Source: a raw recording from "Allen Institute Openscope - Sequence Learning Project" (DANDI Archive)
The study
Head-fixed mice on a running wheel passively watch three 2 s natural movie clips (A, B, C) while two-photon microscopy images four visual cortical areas at two depths each. Random-order sessions come before and after training with fixed A-B-C; the study asks whether cortical neurons come to predict a learned sequence.

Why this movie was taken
It is one of many recordings, not chosen for its content, from a random-order session with no earlier training on record. Awake male mouse 695164 (Cux2-CreERT2;Camk2a-tTA;Ai93), 50 min into the session; lateromedial visual cortex (LM), 257 µm deep. GCaMP6f in upper-layer excitatory neurons brightens when a cell fires. Left: fluorescence, fixed contrast. Right: same field as dF/F over each pixel's clip median, black 0% to white +42%; flickering speckle is noise. Single plane, 142 frames about 0.42 s apart (4 raw frames averaged, blurring fast events), 0-59.32 s, 1.21 µm pixels, motion-corrected, smoothed. Running speed 0 throughout. Onsets (s): B -1.3, grey 0.7, A 2.8, B 4.8, grey 6.8, A 8.8, C 10.8, A 12.8, 14.8, B 16.8, C 18.8, B 20.8, grey 22.8, 24.8, B 26.8, C 28.8, B 30.8, grey 32.8-38.8, C 40.8, grey 42.8, B 44.8, grey 46.8, B 48.8, grey 50.8, B 52.8, C 54.8, B 56.8, A 58.8.

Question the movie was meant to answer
Which cells, if any, change fluorescence, when, and is this related to particular clips or the grey screen?

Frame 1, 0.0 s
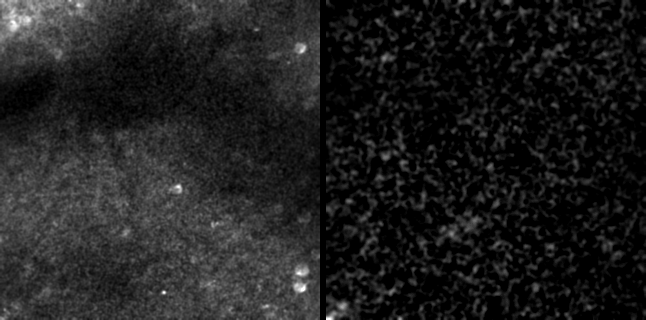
Upper-layer excitatory neurons in LM, a higher visual area, receive input from primary visual cortex, local neighbours and feedback axons. When one fires, calcium enters through voltage-gated channels, binds GCaMP6f and raises its fluorescence; the signal then decays over several hundred milliseconds as calcium is cleared, so single spikes may be lost here while bursts should show. In other work, such cells fire sparsely and selectively to natural movies. This session, with no prior training on record, asks what the clips or grey evoke before any sequence is learned.

Clip B has been playing for about 1.3 s and the mouse is still. Most of the population is near its usual calcium level: a few somata stand out in raw fluorescence, including a close pair near one edge and one mid-field, but none is clearly raised in dF/F. Their brightness therefore probably reflects resting calcium or indicator expression rather than a new burst. The clearest candidate for activity is a patch at the lower-left corner, though an edge effect of motion correction is possible; a faint lower-central patch barely exceeds noise. The dark band crossing the tissue is probably the shadow of overlying vessels, which would hide cells there. One frame cannot tie either patch to B.

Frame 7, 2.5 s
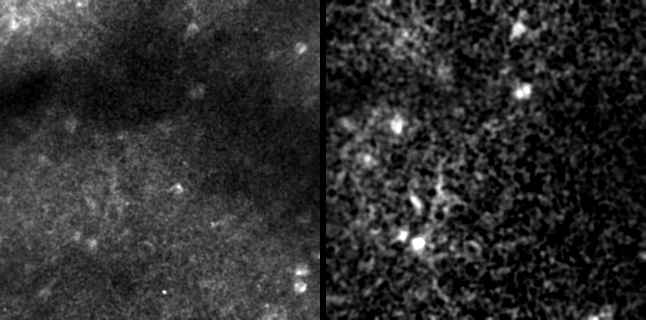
A small group of LM neurons becomes active almost together late in the grey period, after about 2 s of quiet. The lower-left patch had faded while B was still playing, and the switch to grey evoked no clear response. Then, within one averaged frame, roughly half a dozen compact spots rise strongly in dF/F, including two neighbours low in the left half and cells under the vessel shadow; several match somata that now stand out in raw fluorescence.

Neuropil around the left-hand cells brightens too, and a thin branching process, probably a dendrite, becomes visible, suggesting shared input or a brief local network burst. The resting-bright cells stay in place without matching rises, so a focus shift is less likely, though not excluded.

A starts at about 2.8 s. Even if averaging overlaps that onset slightly, a visual response would have little time to develop. Spontaneous synchronous firing seems likelier, but one event cannot separate this from a delayed response to grey.

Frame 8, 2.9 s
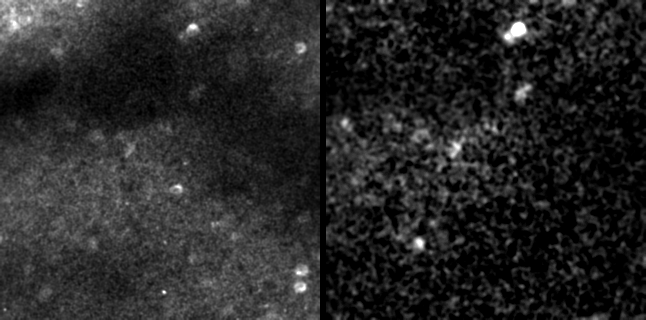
The shared rise collapses within one averaged frame, while one LM neuron near the top edge, already raised before A, climbs further. Its soma now also stands out in raw fluorescence as a bright cap, as expected for GCaMP6f excluded from the nucleus, so continued firing is likely. A started only about 0.1 s ago, so this rise cannot be credited to the clip.

Of the two low left neighbours, one falls to background and the other stays raised but dimmer; the cell under the vessel shadow also dims. GCaMP6f clearance after a short burst could explain these falls: its half-decay in another transgenic line is about 140 ms [PMC4177405]. The branching process has vanished too, while a short oblique structure and a faint ring-shaped soma appear higher up. The resting-bright mid-field and right-edge somata keep their place and outline throughout, so brief firing by a changing set of cells still explains the episode better than brain movement, although a single plane cannot rule out a small axial shift.

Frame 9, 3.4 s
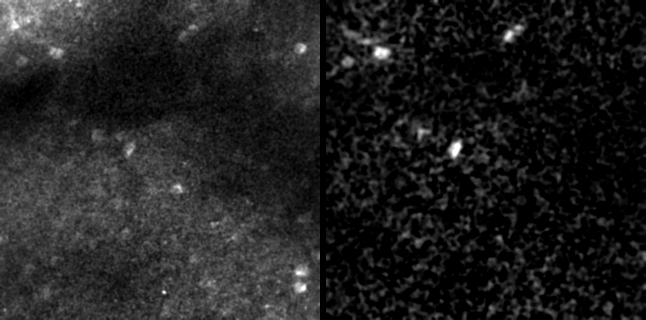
LM's active set changes again about 0.6 s into A, late enough for a visual response. A soma near the upper-left edge, only faint before, rises sharply in dF/F, and dimmer spots appear beside it. The short oblique structure, already rising at 2.9 s, strengthens into a compact body, probably part of a soma or proximal dendrite. The upper-left cell is the better candidate for an A response because its rise is new.

Meanwhile, the bright cap near the top edge dims, leaving its signal shared with a small separate body just beside it that was already faintly visible at 2.9 s, and the last low-left cell returns to background. GCaMP6f decay can account for both falls. The resting-bright mid-field and right-edge somata keep their outlines, so firing that passes briefly from cell to cell fits better than a change in imaging depth. A repeat of A is needed to test both candidates.

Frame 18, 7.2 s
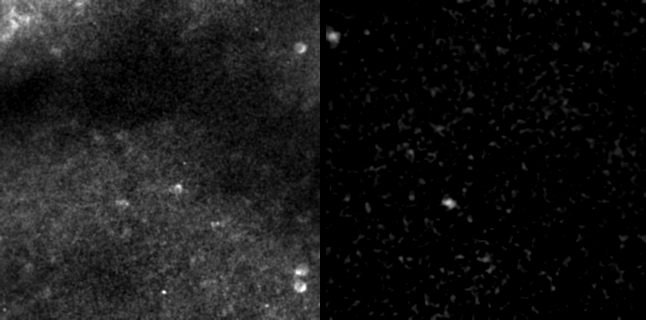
LM settles back to sparse activity, and the spots seen early in A do not persist. By 4.2 s, with A still playing, the upper-left soma, the oblique body and the top remnant have all returned to background in dF/F, as GCaMP6f decay predicts. One episode cannot say whether A drove them.

New signals appear late in A. A compact spot low in the right half, near the right-edge pair, brightens weakly at 4.6 s and is gone in B. A soma left of centre also brightens faintly then, fades, and fires most strongly 1.5 s into B (6.3 s). It is still raised now, 0.4 s into grey, but it started before the switch, so grey cannot be credited. A second soma just below it brightens faintly at the same late phase of B.

A structure at the left edge rises late in A, peaks around 5.9 s, about 1.1 s into B, and is fading now. Its activity lasts over 2 s and spans both clips, and an edge artefact remains possible. The mid-field cell brightens only briefly during B.

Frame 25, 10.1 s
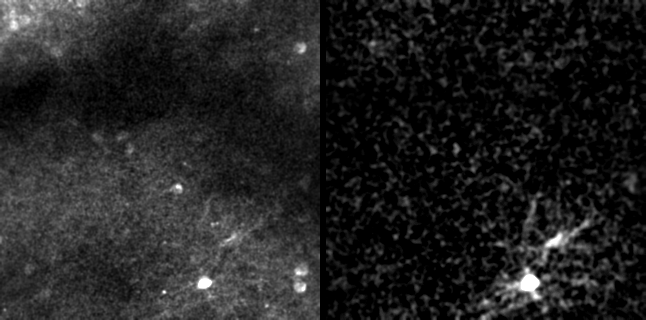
One LM neuron low in the field fires what is probably a strong burst about 1.3 s into the second A, the clearest single-cell event so far. Its soma goes from near background to saturation in both signals within one averaged frame. Fine processes radiating from it and a thicker oblique segment nearby brighten too, probably as calcium enters dendrites during back-propagating spikes or strong synaptic input. The oblique segment could instead belong to a second active cell. The right-edge and mid-field somata keep their outlines, so axial movement is an unlikely cause.

The timing allows a response to a later part of A, but no comparable rise was noted during the first A, so spontaneous firing remains possible. The upper-left candidate has not clearly returned, further weakening its link to A. Before this burst no soma fired strongly: the soma left of centre lost its signal by 7.6 s and the left-edge structure faded, although thin processes in the low field lit briefly at 8.8 s, just as grey gave way to A.

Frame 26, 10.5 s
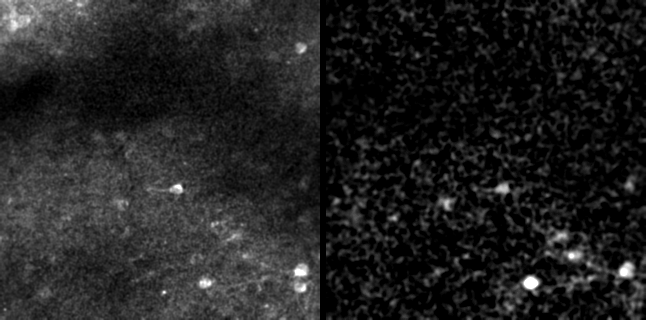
The low-field neuron keeps much of its calcium signal while a few other LM cells brighten late in A, about 1.7 s after its onset. Its soma is still at the top of the display range and only about a third dimmer overall. GCaMP6f has a half-decay near 140 ms in another transgenic line and 350 ms after viral delivery [PMC4177405], so the cell probably went on firing at a lower rate. Its surrounding processes fade almost completely, perhaps because thin dendrites clear calcium faster.

The upper cell of the right-edge pair rises sharply while its close neighbour barely changes in dF/F, which favours cell-specific firing. The mid-field cell also rises, with a thin process beside it, and another process runs in from the right-edge pair; these are probably dendrites filling with calcium. The oblique segment dims along with the low-field cell's processes.

A compact spot between the low-field neuron and the pair rises as well. It also brightened weakly at this late phase of the first A (4.6 s), so it is a candidate for a response to the end of the clip. The next two A presentations will test this.

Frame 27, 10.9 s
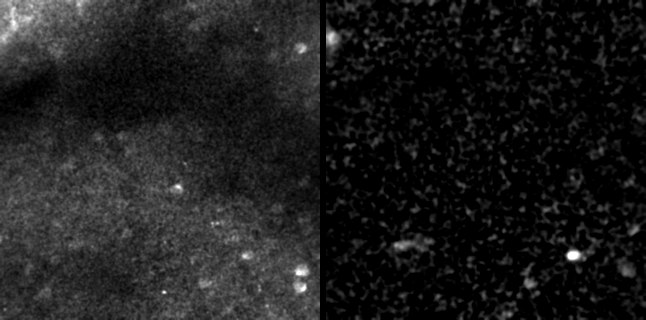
One LM neuron low in the right half, between the low-field cell and the right-edge pair, brightens strongly as A gives way to C. Its compact body saturates in dF/F and gains in raw fluorescence. It was already rising at 10.5 s and C began only about 0.1 s ago, so C probably did not start this activity. The same cell brightened weakly at the end of the first A (4.6 s), so a response to the last part of A now fits at least as well as spontaneous firing, though two trials are few.

The other late-A signals collapse. The low-field soma loses about three quarters of its rise in one averaged frame, as expected from calcium clearance once firing stops, and the mid-field cell returns to background. The upper right-edge cell also fades, and the thin processes near it and the mid-field cell go with it. Its close neighbour holds steady, which supports cell-specific firing rather than a focus shift.

An elongated low-left patch appears, probably an active dendrite or cell, and the upper-left edge structure seen at 5.9 s rises again, where an edge artefact remains possible.

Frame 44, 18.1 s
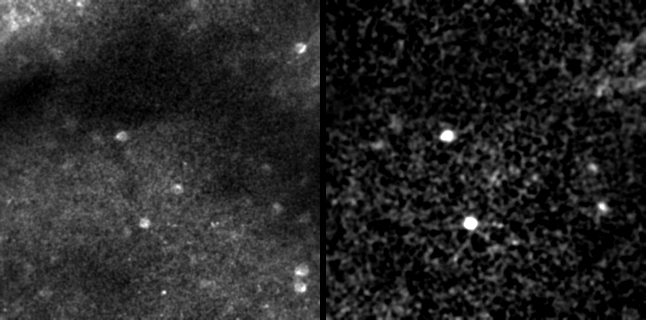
LM cells repeat some of their earlier timing in A, then several neurons become active together about 1.3 s into B. The low-field neuron stays silent in the third A but bursts again 1.2 s into the fourth (16.0 s), almost the same phase as at 10.1 s, and is still bright at 1.6 s. It is therefore a good candidate for an A response that fails on some trials. A soma near the top edge bursts with it. The low-right cell of 10.9 s rises again at the end of the third A and faintly at the end of the fourth, so it has now risen late in every A. Around the end of C (12.6-13.0 s) an upper-left soma brightened too.

Now two somata, one at the lower border of the vessel shadow and one lower and left of centre, saturate in dF/F and emerge clearly in raw fluorescence. The lower one sends out thin processes, probably dendrites. Two right-hand cells are raised less; one of them peaked a frame earlier, 0.9 s into B. Signal between cells lifts diffusely, suggesting shared input or a change in network state. The mid-field soma keeps its outline, favouring firing. The lower soma was faintly raised at this phase of an earlier B (6.3 s) but not at 0.0 s, so B selectivity is unproven.

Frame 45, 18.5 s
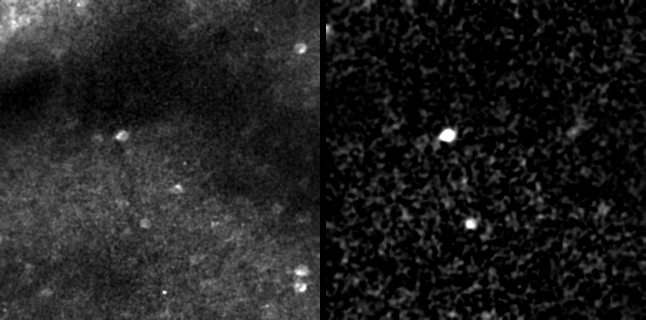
The shared activation late in B breaks up, and the soma at the shadow border outlasts the others. About 1.7 s into B it still saturates dF/F and is brighter in raw fluorescence than at 18.1 s, now with a more ring-like outline. GCaMP6f should lose much of a brief burst's signal over 0.4 s, so this neuron kept firing.

The lower soma loses about half of its rise and becomes a dim ring in raw fluorescence with a smaller dF/F spot, while its processes disappear, consistent with firing ending and calcium clearing. The two right-hand cells fade to faint, diffuse remnants, and the signal between cells drops too, so any shared input or network state was brief.

The mid-field soma and the right-edge pair keep their outlines, so these separate rises and falls reflect firing and calcium clearance better than a change in imaging depth. C has not begun, so it cannot explain the change.

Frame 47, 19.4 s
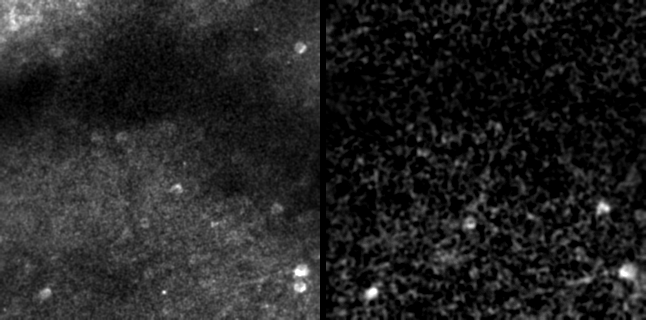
LM's active set switches between the end of B and 0.6 s into C. A low-left soma, at background in dF/F 0.1 s into C, now nearly saturates it and stands out in raw fluorescence, making it the best candidate here for a C response. The upper right-edge cell and another cell above it brighten too, but both were already faintly raised at 18.9 s, too early to credit C; the cell above had also burst 0.9 s into B. A thin process leading toward the right-edge pair becomes visible, probably a dendrite filling with calcium.

The shadow-border soma lost about 80% of its rise by 18.9 s. With a half-decay near 140 ms, as in another GCaMP6f transgenic line [PMC4177405], clearance alone can do this in one averaged frame, so its firing simply ended. The lower soma had also fallen to background, yet now returns as a weak ring, so it probably fired again weakly. Only another C can test whether any of these rises is selective.

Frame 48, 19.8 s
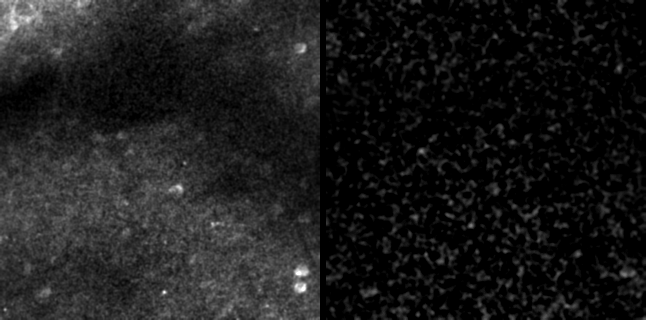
LM falls almost silent again about 1 s into C, with every raised signal dropping within one averaged frame. The low-left soma loses about 70% of its rise and becomes a faint patch in both signals, and the upper right-edge cell keeps only a weak dF/F remnant. The cell above that pair, the weak ring and the thin process all fall to background.

GCaMP6f clearance removes the same fraction from strong and weak signals, so several short bursts that ended together can explain this collapse. The background between cells darkens as well, which suggests that a shared input or network state also subsided. The right-edge pair and the mid-field soma hold their places and outlines, so movement is not needed. If C drove the low-left soma, its firing was brief and was not sustained through the clip.

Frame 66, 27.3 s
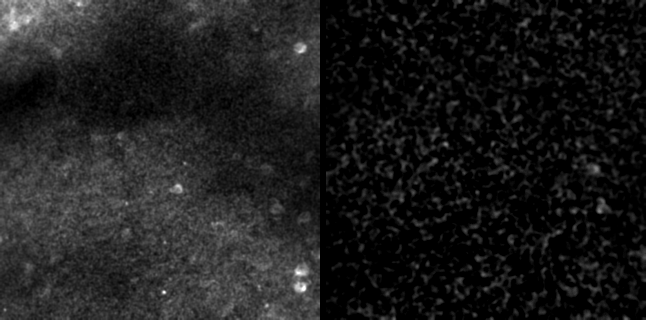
LM shows a few local signals late in C and during the next B, quietens through four seconds of grey, then begins to stir as B returns. The upper right-edge cell fires again 1.4 s into C (20.2 s). The upper-left edge structure, faintly raised late in C, saturates dF/F by 0.2 s into B, too soon to credit that clip, stays strong at 1.5 s and is gone by 24.8 s. This is its third rise lasting about 2 s or more, slower than any soma's; its edge position leaves motion correction as a rival.

The lower soma that burst 1.3 s into the previous B brightens again 1.5 s into this one (22.3 s), as it did faintly at 6.3 s, making it the best B candidate so far. A thin process below the mid-field soma and a patch to its right strengthen during B and persist into grey, probably dendrites with raised calcium. The shadow-border soma does not return, weakening its link to B.

Now, 0.5 s into B, two right-hand somata show faint rings and weak dF/F rises. One of them burst 0.9 s into B at 17.7 s, so an early visual response is plausible.

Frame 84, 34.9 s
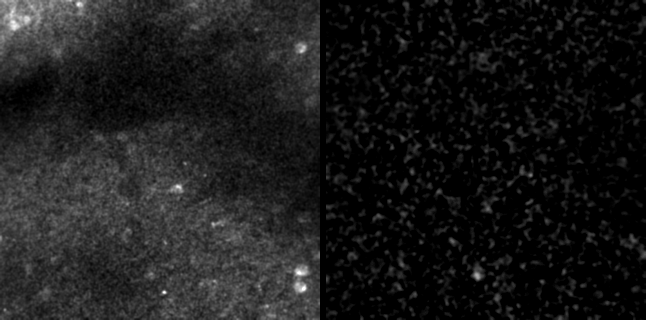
LM repeats part of its earlier B pattern, then one upper-left neuron bursts as C gives way to B, and the population falls nearly silent in grey. In the first B both right-hand somata peak 1.0 s in (27.8 s), the upper one saturating dF/F. At 1.4 s (28.2 s) the lower soma left of centre saturates, almost the phase at which it burst at 18.1 s, together with the resting-bright soma near the upper right edge. B therefore probably drives the lower soma, although it stays quiet in the next B. One right-hand soma fires again 0.6 s into C, as at 19.4 s.

The upper-left soma saturates both signals at 30.7 s, at the very end of C, stays bright for about 0.8 s of B and is a faint dF/F remnant by 1.6 s. The right-edge pair and mid-field soma hold their outlines, so this is firing. It rose too early for B to have started it, and the same soma brightened around the end of C at 12.6 s, so a response to late C or its offset fits best.

At 34.5 s, in grey, a soma low in the field brightens strongly but briefly and is fading now, too little to call a grey response.

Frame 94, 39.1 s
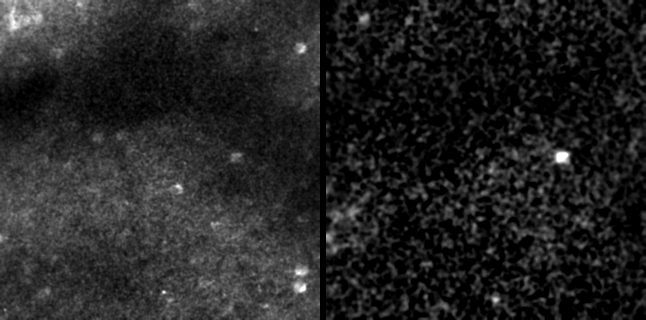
LM keeps firing sparsely through prolonged grey, with single neurons bursting at different times and no change on the screen to trigger them. An upper-left soma saturates both signals from 36.6 to 37.4 s, nearly 4 s after grey began. By 37.9 s it has dropped to a faint dF/F remnant, as expected from calcium clearance, then it bursts again at 38.7 s and is fading now. This soma lies about 15 µm from the one that burst as C gave way to B and has a different outline, with a process descending from it. It is therefore a second neuron, and its firing in grey says nothing against the first cell's link to C.

The lower cell of the right-edge pair also brightens at 38.7 s while its upper neighbour does not. Now a right-hand soma below the vessel shadow saturates dF/F and emerges in raw fluorescence. Signal between cells has been lifting since 38.3 s and is now stronger, probably from rising neuropil activity or a shift in network state. The mid-field soma and right-edge pair keep their outlines, so movement would not explain one isolated strong rise. Spontaneous firing fits best.

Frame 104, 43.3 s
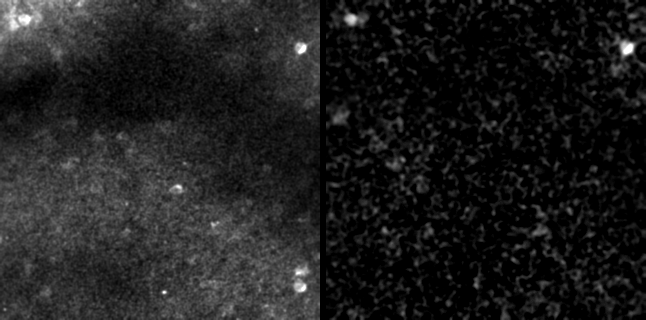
LM keeps handing activity between a few cells as grey gives way to C and then returns. The right-hand soma from 39.1 s has cleared by 40.0 s, while a compact spot near the lower edge, well to the left of the low-field neuron, and spots at both side edges are bright, still in grey. The lower-edge spot is fading before C begins, so its activity is probably spontaneous; edge artefact remains possible for the side spots.

In C, the lower soma that favoured late B brightens weakly from 0.4 to 0.9 s, so it is not exclusive to B. By 1.3 s a soma above the right-edge pair rises, then dims at 1.7 s and is gone in grey, a fall that fits calcium clearance. It lies about 35 µm from the cell raised in C at 19.4 s, so it is not a repeat of that response.

The upper-left soma that burst at the end of C at 30.7 s saturated both signals at 42.9 s, about 2.1 s after this C began, and is already decaying now, 0.5 s into grey. It also rose at 12.6 s. Those C clips were followed by B, grey and A, so it tracks the end of C, not the next image. The resting-bright upper-right soma also saturates now, but it fired late in B at 28.2 s.

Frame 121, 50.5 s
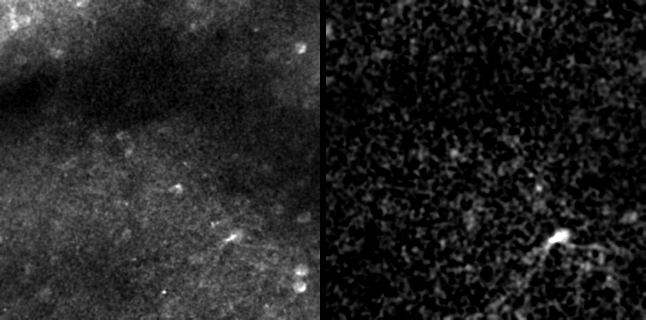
An LM neuron low in the right half probably fires a strong burst about 1.7 s into B. Its elongated soma, at background 0.4 s into B, now saturates dF/F and stands out in raw fluorescence. Thin processes branch from it, probably dendrites with calcium raised by back-propagating spikes or shared input. It sits where the oblique segment lit 1.3 s into A at 10.1 s, so that segment was probably this second neuron, which is then not selective for B. The right-edge pair and mid-field soma hold their outlines, so movement is an unlikely cause.

Before this, both somata from 43.3 s had cleared by 43.8 s, so their firing was brief. In the preceding B a right-edge spot saturated at 1.1 s, close to its smaller rise 0.8-1.2 s into B at 31.6-32.0 s, while the lower soma stayed quiet. In the present B, one of the two right-hand somata that peaked 1.0 s into B at 27.8 s nearly saturates again at 0.8 s (49.6 s), and the lower soma rises only weakly at 1.3-1.7 s. B responses therefore seem to recur at similar phases but vary greatly in size and often fail.

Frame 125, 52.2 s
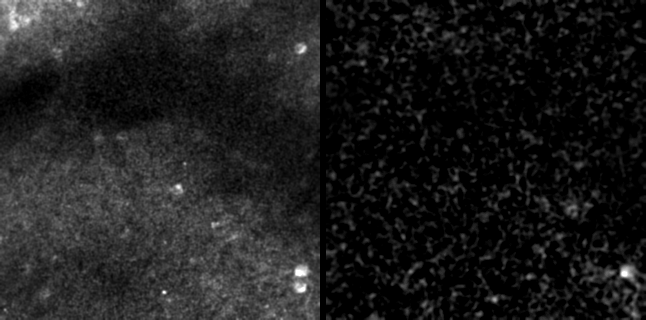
The low-right LM neuron stops bursting and clears its calcium through grey, and a different cell then fires with no change on the screen. Its soma loses more than half its rise by 50.9 s, then dims more slowly, is faint by 51.7 s and is close to background now. The first drop fits GCaMP6f decay; the slower tail outlasts it, so a few further spikes are probable. Its processes and the lifted background vanished in a single step by 50.9 s, perhaps because thin dendrites clear calcium faster.

Now, 1.4 s into grey, the upper cell of the right-edge pair nearly saturates dF/F and brightens in raw fluorescence, while its close neighbour stays at baseline. That favours firing by one cell. The same upper cell also rose in late A, in B and in C, so it is probably active spontaneously rather than tuned to grey. A weak patch above the decayed soma, present since 51.7 s, barely exceeds noise.

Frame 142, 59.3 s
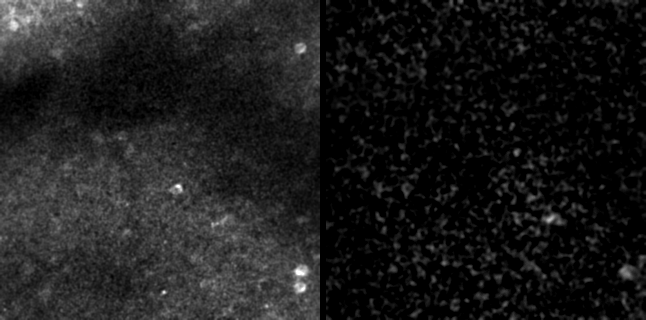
LM finishes with brief single-cell bursts, the strongest clustered around the end of C. The upper right-edge cell clears by 0.6 s into B. That B evokes only weak, staggered rises, but in familiar cells and order: a right-hand soma at 1.1 s and the lower soma left of centre at 1.5 s. A soma near the top edge then saturates dF/F 0.7 s into C, soon enough for a visual response but without an earlier match.

Late in C a left-hand cell and a right-hand cell below the upper edge fire, and as C gives way to B the upper-left soma saturates both signals, too early to credit B. It is the same soma that rose at the ends of the C clips at 12.6, 30.7 and 42.9 s, so it has now marked four of five C endings, whether A, B or grey came next. A late-C or C-offset response is well supported, though five trials are few. By 1.3 s into B only a right-edge spot still stands out; it also rose in two earlier B clips, but its edge position leaves movement artefact possible.

Now, 0.5 s into A, an oblique process and the upper right-edge cell brighten weakly. The recording stops before the late phase of A at which the low-field and low-right cells fired.

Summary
Upper-layer excitatory neurons in LM combine visual, local and feedback input. Firing admits calcium, which GCaMP6f reports until it is cleared. Over 59 s most cells stayed near baseline while a few fired brief bursts, usually gone within one to three averaged frames. A group of cells fired almost together late in grey (2.5 s) and faded by 4.2 s. A low-field soma burst 1.3 s into A (10.1 s) and again 1.2 s into a later A (16.0 s). Several cells rose late in B (18.1 s); the shadow-border soma lasted longest (18.5 s). A soma left of centre fired then and again 1.4 s into B at 28.2 s. An upper-left soma burst as C ended (30.7, 42.9, 56.8 s, weaker at 12.6 s). Activity continued through long grey, including a neighbouring upper-left soma (36.6-38.7 s) and a right-hand soma (39.1 s). The resting-bright cells held their outlines throughout, so most changes reflect firing rather than brain movement, although one plane cannot exclude small axial shifts. The clip ended nearly quiet.

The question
Partly yes. A few cells changed at repeated phases of particular clips. A low-right cell rose at the end of all four complete A clips (4.6, 10.5-10.9, 14.7, 16.8 s), strongly only once. The low-field soma burst 1.2-1.3 s into two of those four. The upper-left soma rose about 2 s after C began in four of five C clips, whether A, B or grey followed, so it marks late C or its offset. The soma left of centre rose 1.3-1.5 s into B in five of nine complete B clips (6.3, 18.1, 22.3, 28.2, 54.3 s), strongly in two, but also weakly in C at 41.2 s; this link is weaker. When clip labels are shuffled, the low-right, low-field and upper-left links are rarely matched (about 1 in 1000 or fewer each); with 48 active sites tested, the low-right link is the firmest. No cell was shown to respond to grey: bursts there (36.6-39.1, 52.2 s) came without a stimulus change and look spontaneous. Few repeats and 0.4 s averaging limit the answer.

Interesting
1. Clip-locked cells kept their timing but varied greatly in size, often failing. In mouse V1, responses to a repeated natural movie are likewise sparse episodes precise in time but unstable in gain across weeks [PMC8397750]. I am fairly sure for the low-right and upper-left cells, less for the B cell. Averaging all repeats in the session would test each one.

2. The upper cell of the right-edge pair rose in late A (10.5 s), B (17.7 s), C (19.4, 20.2 s) and grey (52.2 s), while its close neighbour changed little, and the neighbour rose alone at 38.7 s. They probably have separate input and the upper cell may be spontaneously active. I am fairly sure they fire separately. Neuropil-corrected traces over the whole session would test this.

3. Signal between cells lifted as somata rose (2.5, 18.1, 39.1 s), in B or grey, without running. Arousal or network state could drive this, but brightness drift could too. Brief abnormal synchronous events are another possibility; they were seen in one of seven mice of this genotype elsewhere [PMC5604087]. Confidence is low. Compare with pupil size and the other simultaneously imaged planes.

